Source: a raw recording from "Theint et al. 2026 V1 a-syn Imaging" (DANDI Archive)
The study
Lewy body dementias involve alpha-synuclein aggregates in cortical neurons and impaired visual perception. The authors inject primary visual cortex (V1) of Thy1-jRGECO1a mice with alpha-synuclein pre-formed fibrils, which seed aggregates, or a control solution, and image the awake mice through a cranial window over the following months.

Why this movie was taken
It is one of many recordings collected to measure spontaneous and visually evoked activity. This one is spontaneous activity, 4 months after injection, in an awake head-fixed mouse facing a black screen, with no grating stimulus; the file does not say whether it got fibrils or control. Two-photon imaging of upper-layer V1. Left: jRGECO1a fluorescence, shown in grey, brighter when neurons and their processes fire; it does not report aggregates. Right: the same field as dF/F above each pixel's 30th percentile, 0% (black) to +60% (white), smoothed, dim pixels damped; faint flickering grain is photon noise. Pixels 1.1 µm. The clip is a 59.6 s excerpt (600 of 3000 raw frames), 4 raw frames averaged per frame, 0.4 s apart. Sideways motion was rigidly corrected; depth motion and bleaching were not. It may be uneventful.

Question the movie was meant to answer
What spontaneous activity do neurons in this field show, and where and when does it occur?

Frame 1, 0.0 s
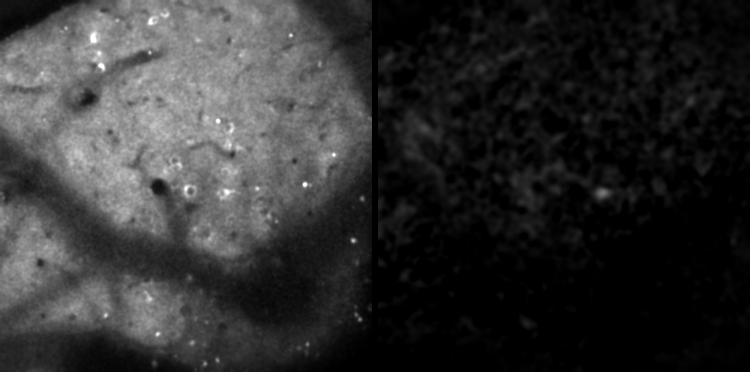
This is upper-layer V1 in an awake mouse, where excitatory neurons carrying jRGECO1a sit in a dense felt of dendrites and axons, the neuropil, which supplies most of the even fluorescence. When a neuron fires, calcium enters through voltage-gated channels, binds the sensor and brightens it; the signal rises quickly and typically decays over several hundred milliseconds, so each 0.4 s frame blends closely spaced spikes. A few cell bodies stand out as bright rings because the sensor is largely excluded from the nucleus. The compact bright specks are probably sensor accumulated in lysosomes or autofluorescent material, and cannot be read as alpha-synuclein aggregates. Blood vessels contain no sensor: the broad dark bands are probably pial vessels shadowing the tissue, and the small round holes and thin dark lines are penetrating vessels and capillaries.

With only a black screen in view, the recording probes activity driven internally by recurrent cortical input and by arousal or movement. At this moment the network is mostly quiet. One soma-sized spot has raised calcium, aligned with a bright cell in the cluster between the large vessel and the field's centre, probably a neuron that has just fired. The neuropil around it is only faintly and patchily elevated, barely above noise, so there is no sign of a population-wide event.

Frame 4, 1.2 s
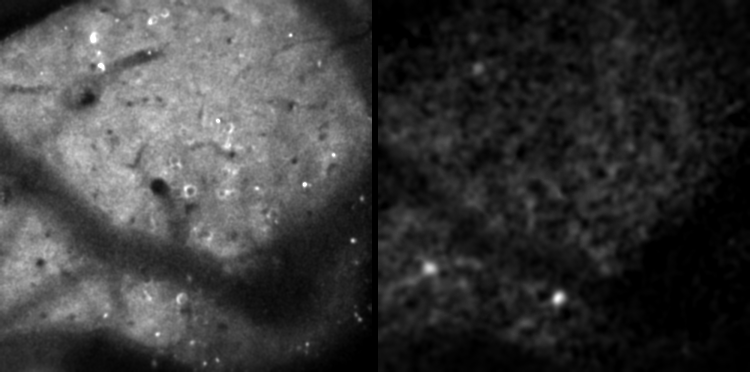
Activity stays sparse and passes from cell to cell. The bright cell active at the start, which lies just beyond the ringed neuron beside the penetrating vessel, is still almost as high at 0.4 s and falls to a trace by 0.8 s, as expected for a brief burst whose calcium is then pumped out. At 0.4 s a sharp point with a short curved tail flashes on the near margin of the large vessel, probably a process rather than a cell body, and is gone by 0.8 s.

Two neurons then become active across the large vessel. One, beside a small round vessel, is faintly raised at 0.8 s and bright by 1.2 s, with a thin streak leading away from it that is probably a dendrite carrying calcium from the same spikes. The other climbs from a trace at 0.8 s to the brightest signal in the field at 1.2 s, and its cytoplasm now stands out as a ring in the fluorescence image, suggesting a burst rather than a single spike. Their near-coincidence could reflect shared input, but one pairing cannot separate that from chance.

The neuropil rises weakly at 0.4 s, falls, and rises again. Slight focus shifts could contribute, so this is not evidence of a population event.

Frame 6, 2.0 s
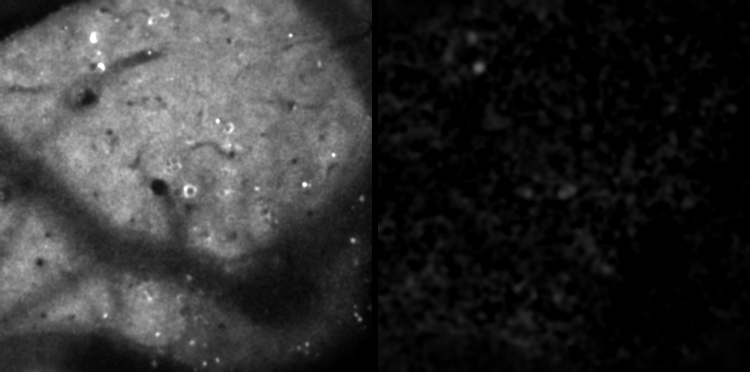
Both neurons across the large vessel stop firing, and the field returns to quiet. They lose more than half of their signal by 1.6 s; by 2.0 s the neuron beside the round vessel is close to baseline and the burst cell keeps only a weak remnant, while its cytoplasmic ring fades from the fluorescence image. This fits spiking that stopped soon after 1.2 s, with calcium then pumped and buffered away as the sensor unbinds it. The probable dendritic streak is already lost at 1.6 s, perhaps because thin processes clear calcium quickly, though it was also much fainter to begin with.

At 1.6 s the bright cell that fired at the start rises a second time, more weakly, and the point on the near vessel margin flickers again; both fade by 2.0 s. A few further spikes are plausible, though a focus shift could add to signals this small.

The neuropil also drops across the field, to its lowest so far. Synaptic and axonal activity may have eased, but capillaries and a few cell rings sharpen at the same time, so a small depth shift probably contributes. That shift could also explain the weak signal at the ringed cell beside the penetrating vessel. Two spots farther off coincide with compact bright specks and are not convincing neuronal firing.

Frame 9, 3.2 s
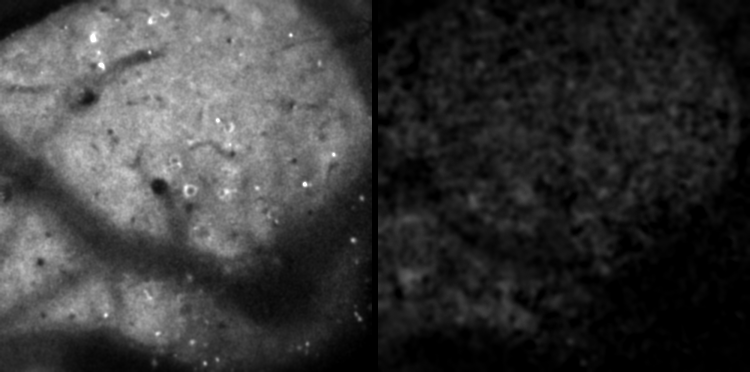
The neuropil brightens across the field, while no cell body shows a clear transient. The rise is slight at 2.4 and 2.8 s, then spreads by 3.2 s through the tissue on both sides of the large vessel, at only about a tenth above baseline. Because neuropil pools calcium from countless dendrites and axons, many processes may be weakly active together, perhaps through a change in arousal or movement, which is not recorded here. Some cell rings and capillaries look softer at 3.2 s, however, so a return from the earlier depth shift could account for part or all of it.

One short, elongated signal appears at 2.8 s on the near margin of the large vessel and is gone by 3.2 s. It could be a brief calcium event in a process, but a single frame beside a vessel edge is weak evidence. The signals at the ringed cell and the compact specks also fade into the background, so nothing suggests sustained firing there.

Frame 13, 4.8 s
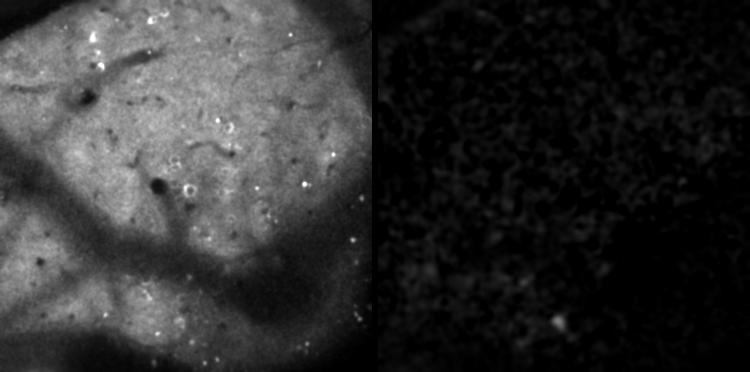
One neuron across the large vessel becomes the main active cell and stays active longer than those seen so far. It rises from baseline to the brightest signal in the field by 3.6 s, holds at 4.0 s, drops clearly at 4.4 s and partly recovers at 4.8 s. Calcium from a single burst should only decay, so the rebound suggests renewed spiking, though capillaries sharpen at 4.8 s and a depth shift could have brought the cell body better into focus.

A weaker signal at a bright cell in the cluster near the centre peaks at 3.6 s and fades by 4.4 s, probably a short burst. Another spot across the vessel brightens mainly at 4.4 s and remains uncertain.

Meanwhile the neuropil falls back almost everywhere, so the rise at 3.2 s was brief. The simultaneous sharpening favours a depth contribution, while the surviving cell signal shows that individual firing does not require a field-wide rise.

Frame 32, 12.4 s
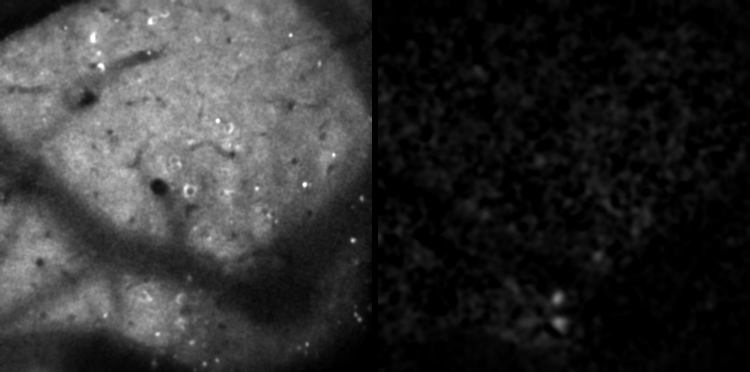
Sparse firing continues, with different neurons taking turns and no field-wide event. The neuron that was active to 4.8 s bursts again at 5.2 s, almost back to its first peak, and is quiet within about a second; calcium left from the earlier burst could not climb like this. A cell near the large vessel's near margin, between it and the field's centre, fires briefly at 6.0 s while the tissue across the vessel glows weakly. At 7.2 and 7.6 s a small crescent-shaped cell beside the ringed cell across the vessel lights up, though it lies at the vessel's edge, where movement can mislead.

At 10.0 s the ringed cell beside the penetrating vessel lights up over its whole body, more convincing as firing than its weak signal at 2.0 s. A compact bright body at a capillary near the centre is raised with it and outlasts it to 10.8 s; it may be part of a cell or a speck moving into focus.

The neuropil falls nearly everywhere by 11.2 s, to its lowest yet, then partly recovers. Lower synaptic drive or a depth shift could explain this.

At 12.0 and 12.4 s the burst cell of 1.2 s and the neuron active at 5.2 s, about 30 µm apart, become active together. Shared input is possible, but one pairing is weak evidence.

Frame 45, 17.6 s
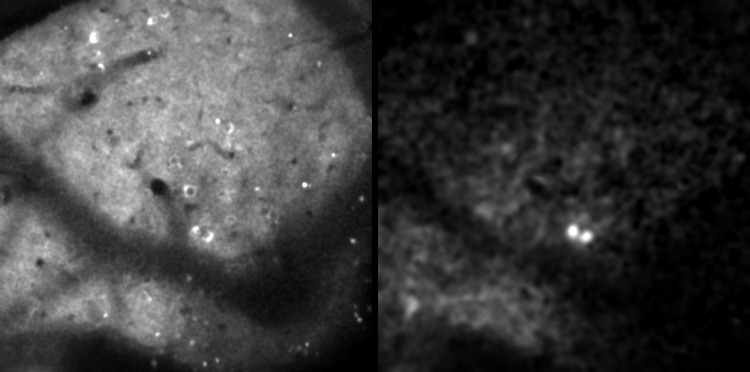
Two adjacent neurons on the near margin of the large vessel fire hard, producing the strongest paired signals so far, each about as strong as the single burst cell at 1.2 s. Neither shows a clear transient at 16.8 s; by 17.6 s both are near the top of the dF/F scale and their cytoplasm stands out in the fluorescence image, suggesting bursts in each. Lying about 15 µm apart, they probably share input, though one coincidence cannot prove it.

The neuropil brightens with them, by roughly 15% across the vessel and along its near side and by only about 5% farther away. A weaker rise across the vessel at 13.2 s subsided by 14.0 s, after the pair seen at 12.4 s had gone quiet. A thin forked process at the far edge of that tissue lights up in both episodes, and in the second it is already bright at 17.2 s, before the neuropil peak. It may be a dendrite or axon engaged by the same local drive.

Between the episodes, the neuron that burst at 5.2 s fires briefly at 15.6 s. Regional activity linked to arousal or movement is plausible at 17.6 s, but the penetrating vessel's outline shifts and some nearby detail softens, so tissue movement probably inflates the neuropil rise and may help expose the two cells.

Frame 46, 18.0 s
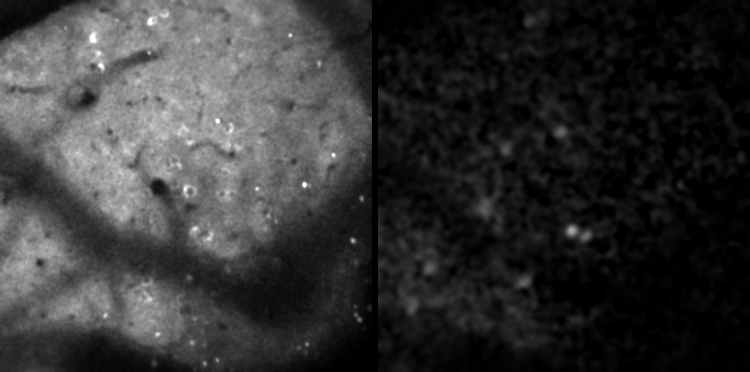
The paired burst eases. Both neurons on the near margin of the large vessel fall by about half within 0.4 s. The one nearer the penetrating vessel now holds clearly more signal than its neighbour. In other Thy1-jRGECO1a mice, anaesthetised, the half-decay after a visual response was 0.1 to 0.2 s (PMC6181368). Calcium from a burst that had stopped at once should therefore have fallen further, so a few spikes probably continued, perhaps more of them in the brighter cell.

The neuropil falls at the same time, most obviously across the vessel. Cell rings and capillaries sharpen as it does, so part of the drop is probably the tissue returning to its earlier depth. The pair outlasts that return, which strengthens the case that they really fired.

Several weaker spots appear, one near the centre and two across the vessel, one of these at the neuron beside the small round vessel. They could be small transients, but refocusing would also brighten cell bodies, so they remain uncertain. The forked process across the vessel is fading too.

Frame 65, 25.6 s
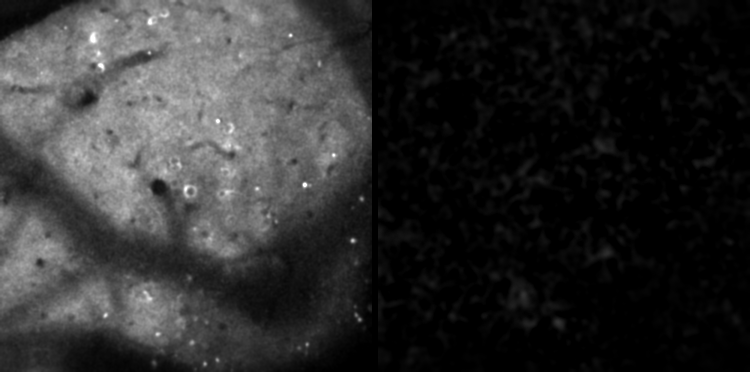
The adjacent pair keeps firing in alternation, and other neurons then take over. The cell nearer the penetrating vessel rises again at 18.4 s while its neighbour still falls; by 19.2 s the neighbour is the brightest cell in the field and the first has halved. Calcium left from one burst should only fall, so each cell spiked again, partly independently. Both are near baseline by 20.4 s. At 18.4 s a curved process also lights up for roughly 100 µm past the penetrating vessel; one short segment is still bright at 18.8 s. It is probably a dendrite or axon, although vessel movement could sharpen the part beside the vessel.

A ringed neuron at the edge of the field, in dim tissue beyond the next dark band, is active from 18.4 to 19.2 s, bursts at 21.2 s and again from 22.0 to 22.8 s, its ring appearing each time. At 20.8 s the bright cell beyond the ringed neuron fires with a short process. The ringed neuron itself rises at 21.2 s, drops, then stays raised from 22.0 to 23.6 s, peaking at 22.8 s. At 23.2 s its surroundings are almost dark, so one neuron can fire without regional recruitment.

Near 25 s the bright cell and the neuron that burst at 5.2 s are active together, before near silence at 25.6 s. The neuropil stays weak, with a slight rise at 24.0 s.

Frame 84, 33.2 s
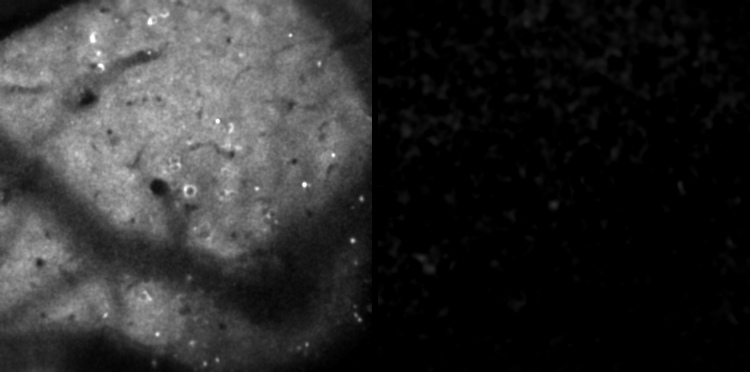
The network stays sparse, with a few single-cell events and one brightly lit process. At 27.6 and 28.0 s the neuron beside the small round vessel, which burst at 1.2 s, fires again while tissue farther along that side glows faintly. At 28.4 s the ringed cell in that tissue brightens for one frame, probably a few spikes; no other cell matches it then. The first neuron has faded by 28.8 s, and a trace returns at 33.2 s, too faint to count as firing.

At 29.6 and 30.0 s the bright cell beyond the ringed neuron is raised, together with the compact body beside the central capillary. At 30.4 s a thin process across the large vessel lights up along roughly 80 µm, ending near the ringed cell there. It is weak at 30.0 s and nearly gone by 30.8 s, while tissue on either side stays at baseline. This fits a dendrite or axon filled with calcium by spikes and cleared quickly, but several specks dim at 30.0 s, so a depth shift may have brought it into the plane.

The neuropil rises weakly at 26.8 s and again at 29.6 s, mainly on the near side of the vessel, and falls to near silence by 31.2 s. Changing synaptic drive is possible, but depth shifts remain an alternative. The persistent signal at a compact speck at 26.8 and 28.0 s is not convincing spiking.

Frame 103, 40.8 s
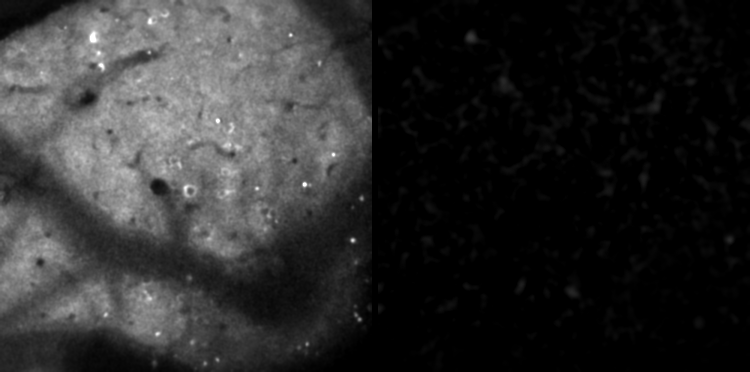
The network remains sparse, with weak regional fluctuations and no burst like the paired one near 17.6 s. The neuropil rises faintly around 34 s, then more clearly at 36.0 s, mainly across the large vessel. With that second rise, the forked process at the far edge of that tissue lights up again, as it did at 13.2 and 17.6 s, so it may share the drive that recruits this tissue.

The bright cell beyond the ringed neuron is raised at 35.6 s, quiet at 36.0 s, stronger at 36.4 s and weaker at 36.8 s. The gap and return fit two small groups of spikes, each followed by calcium clearance, although focus could add to the changes. A weaker spot between the ringed neuron and the penetrating vessel, seen from 34.0 to 35.6 s, lies close to the vessel's edge, so movement is an alternative.

At 38.4 s the neuropil is briefly raised in tissue farther from the large vessel, while the tissue across it stays at baseline, and near silence returns by 40.8 s. Synaptic drive may have shifted between local populations, but a small tilt or depth change could produce the same gradient. The brightest signal at 39.6 s sits on a compact speck, whose brightening probably reflects focus rather than spiking.

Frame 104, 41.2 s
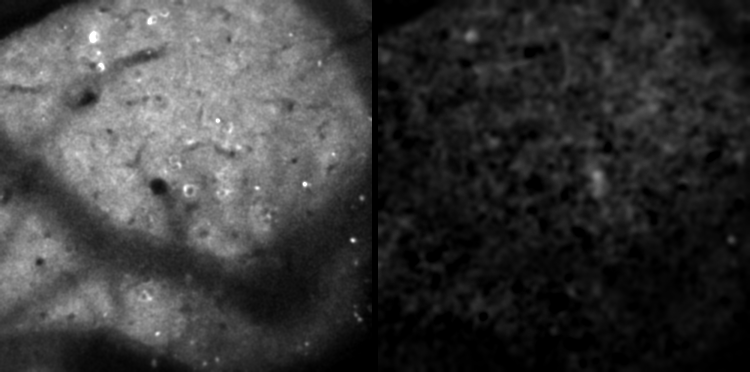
The neuropil brightens across most of the field within one 0.4 s frame, ending the near silence at 40.8 s. The rise is only about a tenth above baseline, strongest in tissue farther from the large vessel and weaker across it. So fast and broad a change could mean that many dendrites and axons became weakly active together, perhaps with arousal or movement. However, the fine structure of the whole field matches its average less well in this frame, and the outline of one penetrating vessel changes, so the tissue has probably shifted and contributes to the rise.

One elongated, soma-sized signal stands above this background. It is centred on a dim ringed cell about 20 µm from the bright cell beyond the ringed neuron and reaches toward that cell, which is itself hardly raised above its surroundings. The dim cell may have fired a few spikes, perhaps with calcium in an adjoining process, but its ring also changes in the same frame, so refocusing is an alternative. No other cell body shows a clear transient, so this is not synchronous bursting.

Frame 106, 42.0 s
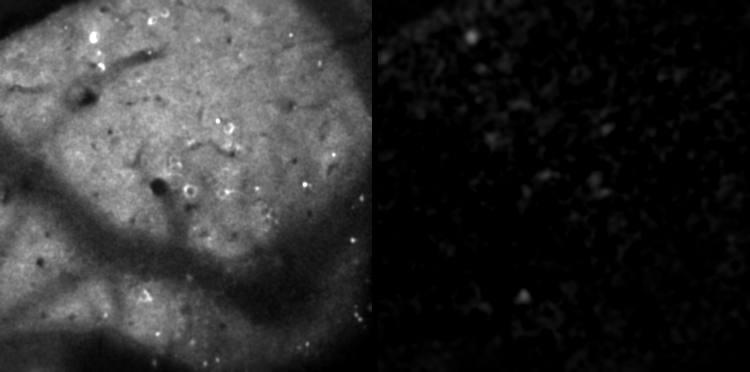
The brief network-wide brightening is over. The neuropil fades in two steps, still patchily raised at 41.6 s and almost at baseline by 42.0 s, so it stood above baseline for less than a second. Weak activity in many dendrites and axons that stops and clears its calcium could decay this fast. However, dark capillary profiles and small specks sharpen and some cell rings change shape by 42.0 s, so the tissue has probably moved in depth again, and the two causes cannot be separated.

The signal over the dim ringed cell beside the bright cell shrinks at 41.6 s and is only a faint remnant at 42.0 s. This fits a few spikes followed by calcium clearance, although refocusing remains possible.

Across the large vessel, a small signal appears at 42.0 s over the ringed cell that brightened at 28.4 s. That cell may have fired, but its ring turns into a compact, angular shape in the same frame, so a focus change is at least as likely.

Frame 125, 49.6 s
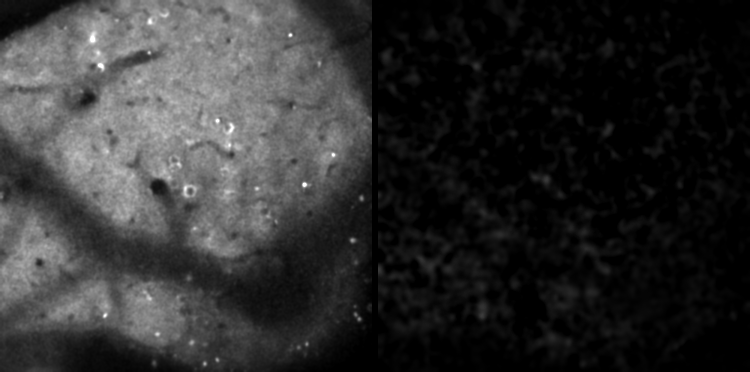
Sparse firing continues, and the clearest event is a ringed cell near the centre that fires at 48.8 s. Its whole body brightens in dF/F and its ring thickens in the fluorescence image within one frame, then it is much weaker at 49.2 s and gone by 49.6 s, as expected once spiking stops and calcium is cleared. The neuropil around it rises only slightly, so the cell stands out from regional activity.

Earlier signals are less secure. At 42.4 s the bright cell beyond the ringed neuron and its dim ringed neighbour are raised together while the rest of the field is dark. Shared input is possible, but both rings sharpen. From 42.8 to 43.6 s the compact body beside the central capillary brightens, as it did near 10 and 30 s, and it is quiet by 44.4 s. It may be part of a neuron firing a few spikes, but several specks elsewhere dim around 42.4 to 43.2 s, so the focal plane had moved and may have exposed it.

The neuropil is near silent at most times from 42.0 to 48.0 s. By 48.4 s it recovers faintly, and by 49.6 s this is mainly near the large vessel and across it. Synaptic drive may have moved between local populations, but depth could contribute. The persistent speck signal, gone by 44.4 s, is not convincing spiking.

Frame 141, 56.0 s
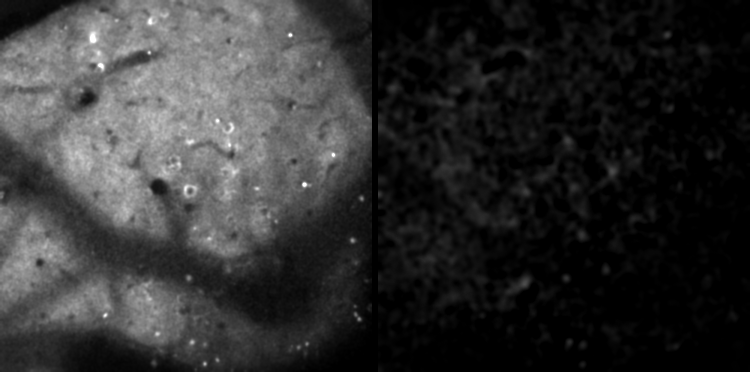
Three neurons near the centre probably take turns while the neuropil fluctuates around them. The ringed neuron beside the penetrating vessel is raised from 52.0 to 52.8 s, strongest at 52.4 s. The ringed cell that fired at 48.8 s then lights up at 53.2 and 53.6 s, well above the broad, weak neuropil rise at the same moment. Some specks also brighten then, so a depth shift probably adds to both the cell and the neuropil.

The neuropil drops to near silence by 54.0 s, when the bright cell beyond the ringed neuron jumps up as the last ringed cell fades. At 54.4 s the ringed neuron reaches its strongest signal yet, with a weaker signal at one of the pair that burst at 17.6 s. These cells rise against an almost dark field, which favours their own spikes over a shared neuropil change, though the field is slightly displaced and refocusing could brighten several cell bodies. All are near baseline by 55.2 s. The 50.8 s spot lies on the penetrating vessel's edge, so movement probably made it.

The neuropil rises again at 54.8 s and 55.6 s and is weaker and patchy by 56.0 s. A wave of synaptic drive is possible, but tissue movement could contribute. By 56.0 s only faint spots remain, including a small one with a thin streak, perhaps a process.

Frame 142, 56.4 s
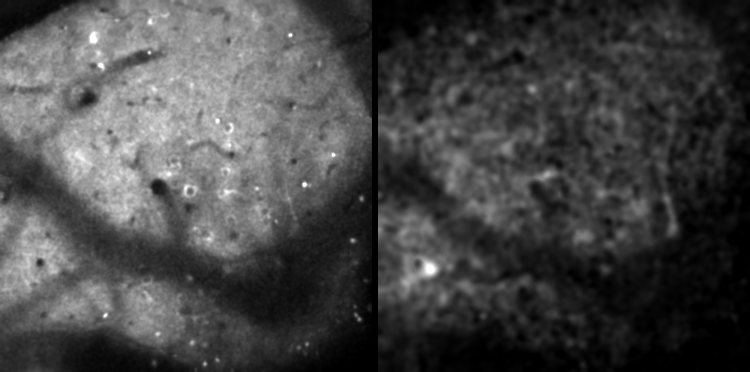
The quiet breaks within one 0.4 s frame: one neuron fires strongly, a long thin process lights up, and neuropil brightens across most of the field, by more than in any earlier frame. The neuron lies across the large vessel, beside the small round vessel, and is the cell that burst at 1.2 s and fired at 28.0 s. It jumps from baseline to the top of the dF/F scale, far above the tissue around it, suggesting a burst.

On the near side, toward the far end of the large vessel, a process brightens continuously for roughly 80 µm and ends in a small swelling; part of it is also newly visible in the fluorescence. It is probably a dendrite filled with calcium by back-propagating or local dendritic spikes, though it may have moved into focus.

The neuropil rise reaches about 20% on the near margin of the large vessel and beside the bursting neuron, and about half that elsewhere, and could reflect shared synaptic drive or arousal. However, the penetrating vessel's outline stretches, nearby cell rings change and the field's fine structure departs more from its average than at the earlier rises, so tissue movement probably contributes. The elongated signal near the ringed neuron lies where a process lit up at 18.4 s, but dark patches border it, so it is unconvincing as firing.

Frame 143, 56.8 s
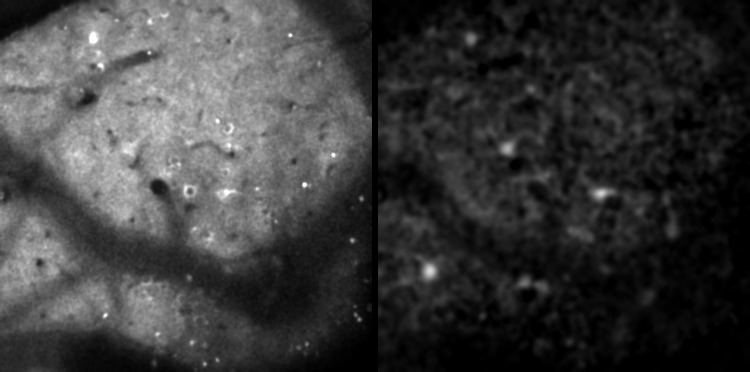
The broad activation collapses while the bursting neuron stays active, so the two separate. The neuropil falls across most of the field within 0.4 s, yet the cell beside the small round vessel keeps a compact, strong signal in the same place, only moderately below 56.4 s. Its calcium probably reflects its own spikes, still clearing or topped up by a few more. The long process loses nearly all its signal except a faint remnant at its swelling, which fits rapid calcium clearance from a thin dendrite, though it may also have slipped out of focus.

As the neuropil fades, a spot on the near side, barely raised before, brightens beside a thin dark vessel, and the bright cell beyond the ringed neuron rises again. Both could be firing, but dark patches border them and capillaries sharpen, so tissue movement probably contributes. The same caution applies to two weaker signals around a dark spot across the large vessel. The compact speck that brightens is not convincing spiking.

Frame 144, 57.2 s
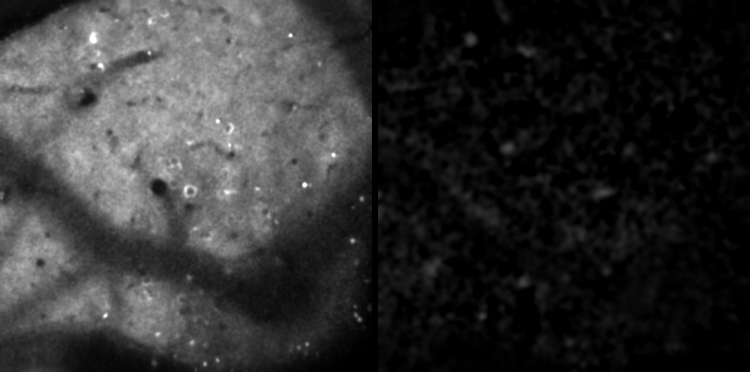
The episode ends and the network returns to near silence. The bursting neuron beside the small round vessel drops from strong to a faint remnant in 0.4 s, after losing only about a quarter of its height over the surrounding tissue in the step before. Calcium left by one burst falls fastest at first, so this slow-then-fast course suggests a few spikes continued into 56.8 s and then stopped, although refocusing may have steepened the second drop.

The near-side spot beside the thin dark vessel and the bright cell beyond the ringed neuron also shrink to weak remnants, while the neuropil settles almost to baseline, with only a trace along the large vessel's near margin. The dark patches bordering both signals largely vanish, and the penetrating vessel becomes round again. Tissue displacement therefore probably inflated those two signals, although the remnants are compatible with some real calcium still clearing.

